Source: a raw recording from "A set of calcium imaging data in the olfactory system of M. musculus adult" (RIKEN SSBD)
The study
Two-photon GCaMP imaging of the living adult mouse olfactory system, from sensory neurons to mitral/tufted cells, comparing activity during nasal airflow and during odors at several dilutions.

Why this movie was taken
It is one recording of many, not chosen for what it shows, so it may be uneventful. A tracheotomized mouse receives ethyl hexanoate 1:100 (inferred from the label 'Ehx100') for 12 s, with artificial sniffing, one cycle per 0.6 s (inferred). Stimulus times are not recorded; onset at about 55 s is inferred from other sampled trials of the series, so the end would be near 67 s. GCaMP3 reports calcium in olfactory bulb mitral/tufted cells (dendrites in glomeruli, inferred). Both panels show the same 354 x 24 µm strip, 0.66 µm per pixel. Top: gray fluorescence, lightly smoothed. Bottom: dF/F against the mean of 48-53 s, 4 µm blur: black no change, red +30%, yellow +80%, white +150% or more, blue -25%, cyan -50%. Frames are 0.096 s apart, each the mean of 3 scans, covering 48.0-75.9 s of 81 s. Detector offset is not subtracted; motion and bleaching are not corrected.

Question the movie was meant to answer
Does fluorescence in this strip change around the odor period or with the sniff cycle, and if so where, when and in which direction?

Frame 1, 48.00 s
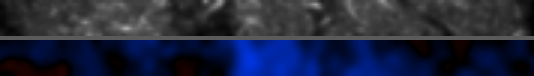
Mitral and tufted cells, the output neurons of the olfactory bulb, probably fill this strip with their dendritic tufts. Each principal cell typically sends one apical tuft into a single glomerulus, where axons of sensory neurons sharing one odorant receptor release glutamate onto it, while periglomerular and short-axon cells inhibit or reshape that input. GCaMP3 reports calcium entering the dendrites with synaptic drive and spikes. The finely textured neuropil here is broken by a dark gap, probably a vessel or the space between glomeruli, so the strip likely crosses several glomeruli.

The tracheotomy separates breathing from nasal airflow, so the artificial sniff sets when air reaches the epithelium. In other work airflow alone can drive sensory neurons, partly through their mechanosensitivity, and pace the bulb. The experiment asks what ethyl hexanoate adds to that rhythm, as excitation or suppression.

The system is now at its pre-odor baseline, yet it is not uniform: the dendritic field beside the gap holds calcium well below its own 48-53 s mean, perhaps by 20%, while most other regions sit only slightly below theirs. Since that mean spans about eight sniffs, this field may be in the trough of a sniff-locked cycle, or in a slower spontaneous lull; one frame cannot decide.

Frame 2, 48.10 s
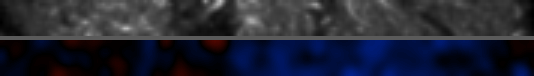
The dendritic field beside the gap regains most of its deficit within a single 0.1 s step, climbing from roughly 20% below its mean to about 5-10% below, and its tuft texture brightens too. A rise this quick makes the slow lull suggested earlier less likely. It would fit the start of a sniff-driven upswing, in which airflow-activated sensory axons release glutamate and calcium enters the tufts through NMDA receptors and voltage-gated channels. GCaMP3 can report such an onset within about 100 ms, though it decays more slowly.

The tissue across the gap also edges up to around its mean, while the more distant dendrites on the near side stay slightly low. That unevenness could mean glomeruli with different sniff phases, but most of these differences are within frame-to-frame noise, and a small tissue movement could mimic the larger rise. Only its return at 0.6 s intervals would tie it to the sniff. Odor is not yet expected.

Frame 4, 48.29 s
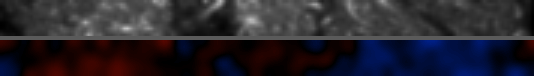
The dendritic field beside the gap completes its upswing, crossing from about 7% below its mean to 2% above it by 48.19 s, then levelling off. Together with the earlier recovery, it has gained roughly 18% in 0.2 s. The tissue across the gap makes a much smaller rise, from about 4% below its mean at 48.00 s to about 4% above it at 48.29 s, while the more distant near-side dendrites remain about 6% low.

The two fields rise nearly together, and the one-frame difference between them is too small to assign separate sniff phases. If one sniff drives both, the unequal size fits separate glomeruli: each takes input from its own receptor type, so airflow sensitivity and local inhibition could set how strongly its tufts respond. At 48.19 s the active zone ends near a band of small bright profiles and darker tissue, plausibly a glomerular border with juxtaglomerular cells.

The tuft texture stays in place, making sideways movement an unlikely cause, though a focus shift is possible. Recurrence every 0.6 s remains the test.

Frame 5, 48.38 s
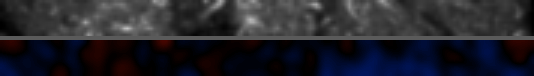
The dendrites on both sides of the gap stop gaining calcium and begin to slip together. The tissue across the gap drops from about 4% above its mean to a patchwork around it, and the field beside the gap slips from about 2% above its mean to 1% below. The distant near-side dendrites stay about 3-5% low, so they show no late upswing of their own.

If this is sniff-driven, glutamate release would be ending and calcium being pumped out of the tufts. GCaMP3 usually takes several hundred milliseconds to dim, so a loss of a few percent in 0.1 s could be the start of such a decay, but it is also close to noise. That both fields turn down in the same frame fits one shared sniff timing on the two sides of the gap, with a stronger effect beside it.

A small patch along the oblique dark band, probably a vessel, rises to about its mean. The change is only a few percent, so noise or blood flow is more likely than dendritic calcium.

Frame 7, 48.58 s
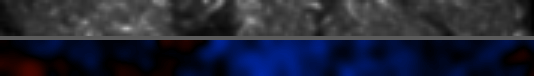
The dendritic field beside the gap sinks back into its trough, about 11% below its mean by 48.58 s, not quite as low as at 48.00 s. This gives a first trough-to-trough interval of about 0.6 s, matching the inferred sniff cycle. The tissue across the gap dips slightly at 48.48 s but then stays near its mean, and the distant near-side dendrites remain modestly low.

The field falls over about 0.3 s, a decline easy to reconcile with GCaMP3, and its concentration in one field, while the others change by only a few percent, argues against a focus shift of the whole strip. Probably sensory-axon glutamate release wanes between sniffs, perhaps helped by periglomerular inhibition, while the tufts pump calcium out.

One cycle is not proof, since breathing through the tracheotomy could move tissue at a similar rate. The next upswing should begin near 48.7 s.

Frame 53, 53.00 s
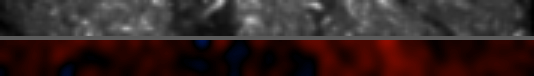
The dendritic field beside the gap has cycled through every sniff since 48.58 s. Each following trough arrives about 0.6 s after the last, the seventh at 52.71 s, and peaks of 2-14% above its mean alternate with troughs of 5-15% below. In the last 0.6 s its calcium fell from about 8% above its mean to 9% below, then climbed back to about its mean. The tissue across the gap follows the same 0.6 s rhythm in step, at roughly a third of the size. Tuft texture does not shift with the cycle, so this supports sniff-paced drive to the tufts, though movement in depth remains possible.

The more distant near-side dendrites behave differently. Their part nearest the small bright profiles flares once to about 17% above its mean at 48.96 s, is gone by 49.25 s, and is up again by about 10% at 53.00 s, with little regular sniff cycling. These look like irregular spontaneous bursts, perhaps of shared synaptic input within one glomerulus. The flare at 48.96 s stops at the bright profiles on one side and near the oblique dark band on the other, which strengthens the glomerular-border interpretation and suggests that this neighbour contains two territories.

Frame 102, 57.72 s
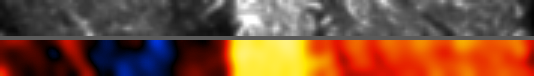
Ethyl hexanoate has probably reached the epithelium and excites every dendritic field in the strip, one after another. The tissue across the gap leads, passing 25% above its mean at about 55.05 s. The field beside the gap follows at 55.14 s, then the farther part of its neighbour at 55.28 s and the nearer part at 55.39 s. Odorant-bound receptors would drive sensory-axon glutamate release, and receptor affinity with feedforward inhibition could set the order. Calcium peaks at about 113% above the mean across the gap (55.70 s), and at 130%, 118% and 100% in the other three on the second odor-driven rise, near 56.0-56.2 s.

The fields then part. Across the gap calcium falls smoothly, without sniff pulses, to half its peak by about 56.6 s and to its mean by 57.72 s, although its neighbours are still driven. Fast adaptation to concentrated odor has been traced to the periphery in rats (PMC4585128), so these receptor neurons probably desensitize or stop firing, though local inhibition could add. An oblique process there clears more slowly and is still about 20% up, perhaps a dendrite of an activated cell.

The near-side fields keep pulsing, at about 73-112% beside the gap and 36-82% in the neighbour, whose peaks and troughs come about 0.1 s later. This supports separate sniff phases and argues against shared movement.

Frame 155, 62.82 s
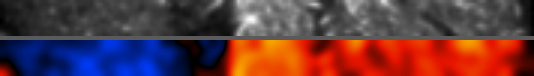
The near-side fields still follow ethyl hexanoate sniff by sniff, but their response has partly adapted. Calcium in the field beside the gap now cycles between about 36% and 73% above its mean, against 73-112% earlier, and its neighbour between about 10% and 43%, against 36-82%. The odor is probably still present, so likely causes are receptor-neuron adaptation and GABAergic feedback that reduces glutamate release from sensory axons. The neighbour still lags by about 0.1 s at both trough and peak, which supports separate glomerular phases.

The tissue across the gap, which lost its strong onset excitation by 57.72 s, kept sinking to about 12% below its mean by 58.7 s and now stays 11-16% below it through the whole cycle, with barely any sniff swing. Its receptor neurons may have adapted so far that even their ongoing, airflow-driven release is lost, and inhibition left by the first burst could add. Lateral inhibition is possible but needs not be strong, and strong cases are scarce in the mouse bulb (PMC6367436). The oblique process has lost its gain. At the far edge, a small spot cycles strongly and peaks near 62.43 s, possibly an earlier-phase glomerulus, though movement at this dim edge could mimic it.

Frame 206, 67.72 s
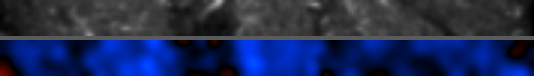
Ethyl hexanoate drive to the near-side fields has probably ended, close to the inferred offset, and their tufts are clearing calcium. Adaptation had continued until then: by 66-67 s the field beside the gap cycled at about 17-54% above its mean and its neighbour at about 0-23%. After its last peak at 66.76 s the near field falls to about 17% above its mean at 67.15 s and 19% below at 67.72 s, and its neighbour from slightly above to roughly 10% below. Neither shows an upswing over a full sniff cycle, so decay of the odor response outweighs any sniff drive. The decline spans several hundred milliseconds, as expected for GCaMP3.

The near field ends slightly below its pre-odor troughs. Lingering GABAergic inhibition, adapted receptor neurons or calcium-activated potassium currents could cause this undershoot, but so could bleaching or focus drift.

The tissue across the gap regained small sniff pulses late in the odor, growing from about 64 s until it rose from roughly 12% to 3% below its mean at 66.76 s, and lost them when the odor drive ended, settling at 14% below. Its sensory input had probably begun to recover from adaptation. The oblique process in the gap brightens near 67.43 s, about one sniff after 66.76 s, so the sniff itself probably continues, though slight movement could contribute.

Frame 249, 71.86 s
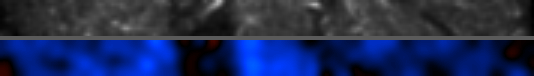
The sniff-by-sniff odor excitation has not returned, but one part of the tissue rebounds. In the neighbour, the dendrites between the small bright profiles and the oblique dark band climb from about 10% below their mean at 67.63 s to 12% above it near 68.3-68.7 s, then slip to about 6-8% below by 70.4 s. The dendrites beyond the dark band stay about 10% low meanwhile, so the dark band separates two territories. Release from inhibition, or rebound firing as the odor drive ends, could produce this off-response.

The field beside the gap is held below its pre-odor level, between about 18% and 27% below its mean. Its sniff swing is usually only about 4%, and at most 8% between 71.28 and 71.67 s, against about 17% before odor. Sniff input is probably still arriving but driving these tufts weakly. Adapted receptor neurons, lingering presynaptic inhibition or reduced mitral/tufted firing could explain this. The deficit stops sharply at the glomerular border, so uniform bleaching cannot account for all of it, though focus drift might.

Tissue across the gap stays about 14-18% low without a clear cycle. The oblique process in the gap brightens to about 30% above its mean with the near field's rise, then fades, suggesting sniff-paced dendritic calcium or movement.

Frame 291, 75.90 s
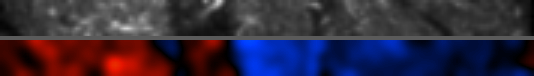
The mitral/tufted dendrites across the gap escape their long calcium deficit, while those beside it stay low. Their calcium turns upward near 72.0 s, about 5 s after the inferred offset, when this tissue was still some 15% below its mean. A small cluster of bright processes leads, passing its mean by about 72.7 s; the rest follows gradually, and the field as a whole crosses its mean near 74.5 s and ends about 14% above it, with the leading processes near 25%. A small swing rides on the rise, low at 75.42 s and high at 75.23 and 75.80 s, so sniff-paced input is probably driving these tufts again. The same processes brighten in place, so extra calcium is more likely than sideways movement, though a tilt in focus could contribute.

This recovery rules out bleaching as the main cause of the earlier deficit. In three other trials on this strip the same tissue recovers at a similar delay, so spontaneous drift is unlikely. Receptor neurons recovering from adaptation could explain it, with fading inhibition, rebound firing or a delayed off-response accounting for the overshoot.

The field beside the gap still cycles weakly, about 16-26% low, and the nearer part of its neighbour sinks to 10-15% low while the farther part stays about 5% low, so post-odor depression persists there.

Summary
In each glomerulus, sensory axons sharing one receptor type drive mitral/tufted tufts, while local inhibition shapes the input. GCaMP3 reports the resulting dendritic calcium. Before odor, the field beside the gap cycled every 0.6 s by about 17% peak to trough, with a weaker in-step rhythm across the gap, probably paced by airflow; its neighbour showed brief irregular bursts. Ethyl hexanoate probably took effect near 55.05 s and excited the whole strip in sequence: across the gap first, then beside it (55.14 s), then the far (55.28 s) and near (55.39 s) parts of the neighbour, to peaks of 100-130%. The tissue across the gap then lost its response within about 2 s and sat 11-16% below its mean, regaining small sniff pulses only after about 64 s. The near-side fields kept pulsing with each sniff while adapting, from 73-112% beside the gap near 57.5 s to 17-54% near 66.5 s. Excitation ended near 67 s. The field beside the gap stayed about 16-27% low to the end, part of its neighbour rebounded briefly near 68.5 s, and the tissue across the gap climbed from 72.0 s to about 14% above its mean.

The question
Yes. Fluorescence rises in every field at the inferred odor onset, but the rise is brief across the gap and lasts until about 67 s on the near side. Sniff-locked cycling is strong on the near side during odor, clear before odor beside the gap, and weak elsewhere; the neighbour lags the field beside the gap by about 0.1 s. Decreases follow excitation: across the gap from about 58 s until after 72 s, and beside the gap after odor. Three other trials on this strip repeat the onset order, the collapse across the gap, both decreases and the late recovery, so random drift or chance does not explain them. Tuft texture shows no sniff-locked sideways movement. Stimulus times are unrecorded, motion in depth is not excluded, and calcium in these dendrites cannot separate lost sensory input from inhibition.

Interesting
1. The field that responds first also fails first: tissue across the gap reaches 113% above its mean, then falls below it while its neighbours still pulse. A highly sensitive receptor type may desensitize or stop firing at this concentration; fast adaptation to concentrated odor has been traced to the periphery in rats (PMC4585128). Confidence is high for the event, moderate for the cause. Weaker dilutions should restore sustained pulsing, and sensory-axon imaging would show whether input is lost.

2. After odor the fields follow separate courses: beside the gap calcium stays depressed with a smaller sniff swing for over 8 s, part of the neighbour rebounds within about 1.5 s of offset, and across the gap calcium recovers and overshoots. Glomerulus-specific adaptation or inhibition could explain this. Confidence is high that they differ, low on mechanism; the rebound is weaker in the other trials. Sensory-axon imaging, GABA-B blockade and different odor durations would help.

3. Odor onset sweeps through the four fields over about 0.35 s, in the same order in all four trials. Receptor affinity, odorant transport and feedforward inhibition could set these latencies. Confidence is high in the order, low in its cause. Changing concentration and flow, and timing sensory-axon onsets, would separate them.

